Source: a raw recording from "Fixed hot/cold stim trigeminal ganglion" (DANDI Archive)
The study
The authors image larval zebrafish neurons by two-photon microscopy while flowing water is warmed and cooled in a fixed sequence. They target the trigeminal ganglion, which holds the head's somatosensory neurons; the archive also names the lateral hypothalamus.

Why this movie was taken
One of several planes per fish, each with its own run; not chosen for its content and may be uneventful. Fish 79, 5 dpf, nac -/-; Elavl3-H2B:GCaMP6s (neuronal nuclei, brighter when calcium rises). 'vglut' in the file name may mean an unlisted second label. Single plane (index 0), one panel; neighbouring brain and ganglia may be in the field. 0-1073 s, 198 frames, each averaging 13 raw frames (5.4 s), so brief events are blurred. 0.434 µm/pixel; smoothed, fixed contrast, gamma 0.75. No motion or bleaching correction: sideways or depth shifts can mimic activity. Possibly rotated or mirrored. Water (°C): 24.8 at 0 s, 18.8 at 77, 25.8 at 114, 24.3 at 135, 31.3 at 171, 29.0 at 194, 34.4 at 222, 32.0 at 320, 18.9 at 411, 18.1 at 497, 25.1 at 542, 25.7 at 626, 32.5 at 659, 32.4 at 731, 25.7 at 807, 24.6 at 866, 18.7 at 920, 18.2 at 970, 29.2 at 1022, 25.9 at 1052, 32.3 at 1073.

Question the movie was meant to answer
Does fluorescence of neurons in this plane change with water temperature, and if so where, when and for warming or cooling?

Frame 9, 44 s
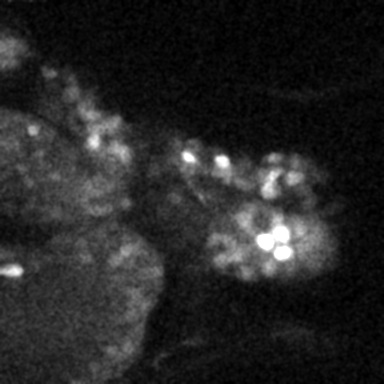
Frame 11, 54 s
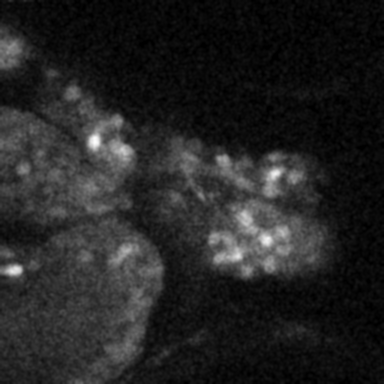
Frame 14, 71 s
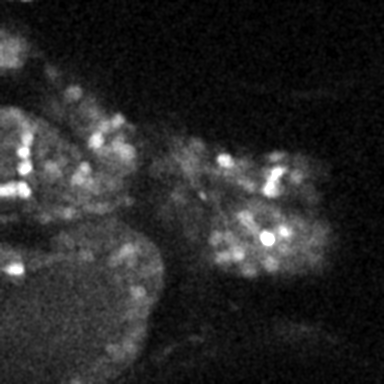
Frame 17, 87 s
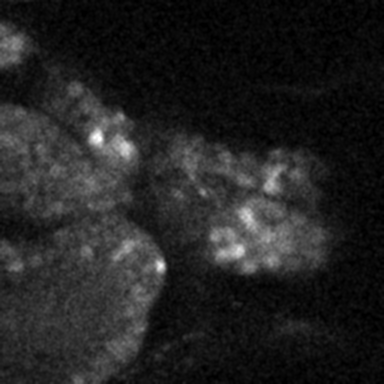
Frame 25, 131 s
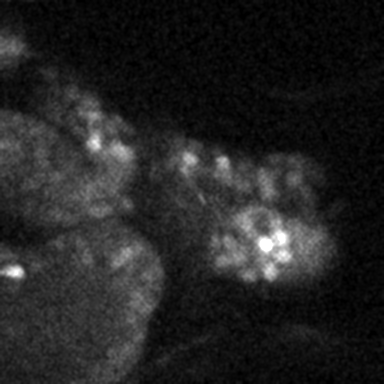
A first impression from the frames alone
A deep brain neuron often lights before or with the movement-linked bursts of the ganglion trio, with a lead that varies from seconds to tens of seconds. Seen: the deep neuron is bright by 27 s while the cluster is at baseline, and the trio fires by 44 s. Per the notes it precedes the 131 s burst by about one frame. It switches on again at 882-888 s, is bright at 888 and 904 s with no trio burst, and the trio fires at 926 s. It also accompanies the 71 and 643 s bursts. Tissue jumps of about 1 µm mark the onsets at 44, 131, 158, 643 and 861 s. Inference: the neuron may carry arousal or motor-preparation drive, with the trio sensing the movement that follows (reafference) rather than temperature. It is not a strict trigger: its lead varies, and the trio fired at 861 s before its later switch-on. In the early bursts the signal looks elongated and later round, so two neighbouring nuclei may be merged early on.

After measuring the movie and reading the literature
Brain neuron and nerve-cluster cells brighten together
In one recording of one fish larva, one brain neuron brightened together with all nine strong bursts of three cells in a nearby nerve cluster, but without a reliable lead, not with the weakest bursts, and not again in the neighbouring plane of the same fish.

The tests that would settle the idea (behaviour, raw frame rate, paralysis) cannot be run here, and the repeat that could be run failed: in the next plane of the same fish a cell at the same place did not jump with 14 cluster bursts (mean 0.07, p 0.15). What follows concerns one neuron in one recording.

The first reader saw a brain neuron light before or with bursts of three cells in a compact cranial ganglion, and suggested that it prepares movement which the ganglion then senses. After registration, the neuron rises at all nine strong trio bursts and in 10 of 13 onsets when weak ones are counted; the three failures are weak bursts. No circular shift of its trace matches this at any of seven trio thresholds, with or (strong bursts) after local background subtraction. It is the strongest of 60 brain nuclei tested alike, but not the only one: four weaker nuclei also pass. It also rises in 11 frames without a burst.

The lead is not established. The pre-burst rise is no better than chance (p 0.21 to 0.77), and the cross-correlation peaks at zero lag. What is raised beforehand is its level, for strong bursts (p 0.005 to 0.027), and slow plateaus in the first and third coolings contribute. At 861 s it rises weakly with the trio without a lead.

Could the data handling have made this? Averaging 13 raw frames blurs each event into 5.4 s, so a lead or lag below that is invisible and separate events may look simultaneous. A single plane can lose or gain cells with depth shifts, which I could not measure directly. Sideways shift is unlikely: jumps came with steps of 0.23 and 0.38 um, while five larger steps gave none. Saturation near the deep cell in frames 14 and 25, and in the trio, clips heights. The cell lies near the field edge, and an extra early source lies beside it.

The plateaus appear in coolings one and three (mean 3.29, 2.79) but not two (0.11), although other cold cells responded and the trio was quiet. Dependence on cooling plus an active state is an inference from three coolings.

A shared movement-related event is my best guess (about 50 percent): tissue steps at bursts exceed chance, but many are small. Motor command, efference copy, feedback and an external stimulus remain open. I did not identify the brain region or the ganglion. The nearest opened paper, PMC6134141, reports swim-locked hindbrain cells. New here is only this pairing. The archive record holds no results.

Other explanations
1. Motor preparation or arousal drive leading the trio (first reader), about 15 percent. For: raised level before strong bursts (p 0.005-0.027), rises at 125 and 637 s. Against: pre-burst rise p 0.21-0.77, lag-0 peak, long plateaus with few bursts, no lead at 861 s.
2. Shared external mechanical or flow stimulus, or the deep cell downstream of the trio, about 20 percent. For: the targeted ganglia are sensory; timing cannot exclude it. Against: burst times differ between runs of the same sequence, which only weakly excludes it; not tested.
3. Sideways or depth shift, about 5 percent. Against: jumps at steps of 0.23 and 0.38 um, none at 5 larger steps, result holds after local background subtraction. Depth shift was not measured directly.
4. A cooling cell coinciding by chance, or post hoc choice of cell, about 10 percent. For: plateaus in two coolings, failure in plane 1. Against: jumps during warming at 158 and 643 s, silence in cooling two, 0/186 shifts at all thresholds.

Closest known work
Nearest opened: PMC6134141: hindbrain cells tightly locked to swim bouts; 5.81 Hz imaging could not separate onset from offset. Same: movement-locked brain neurons. Differs: tail recorded, visual drive, no ganglion or temperature. PMC8260785 (opened): hindbrain nuclei that burst with saccades or ramp seconds before. Same: nuclear GCaMP, ramps and bursts. Differs: eyes tracked, many cells and fish. PMC6947483 (opened): lateral line efferents carry a near-exact swim motor copy and suppress hair-cell output. Same: motor-linked signal paired with a peripheral sense. Differs: fictive swimming; suppression, not excitation. PMC8530527 (opened, first part): reafferent lateral line feedback persists in swimming; partly modelling. Not opened: PMC4841782, PMC6292811. Left as new: only the pairing, in one recording, of one brain neuron that also responds in some coolings with a ganglion trio.

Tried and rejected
Reliable lead: rejected at seven trio thresholds. Shift artefact: unlikely. Merged nuclei as the whole cause: unlikely, though an extra early source exists. "Only brain cell that jumps": withdrawn, four weaker nuclei also pass. "8 of 8" selection: widened to 9 of 9 strong and 10 of 13 onsets. Repeat in other planes and fish: not found. Fourth cluster cell (272,270): weak, excluded. First registration script failed, rerun. Searches found no source paper or cold-plus-movement neuron.

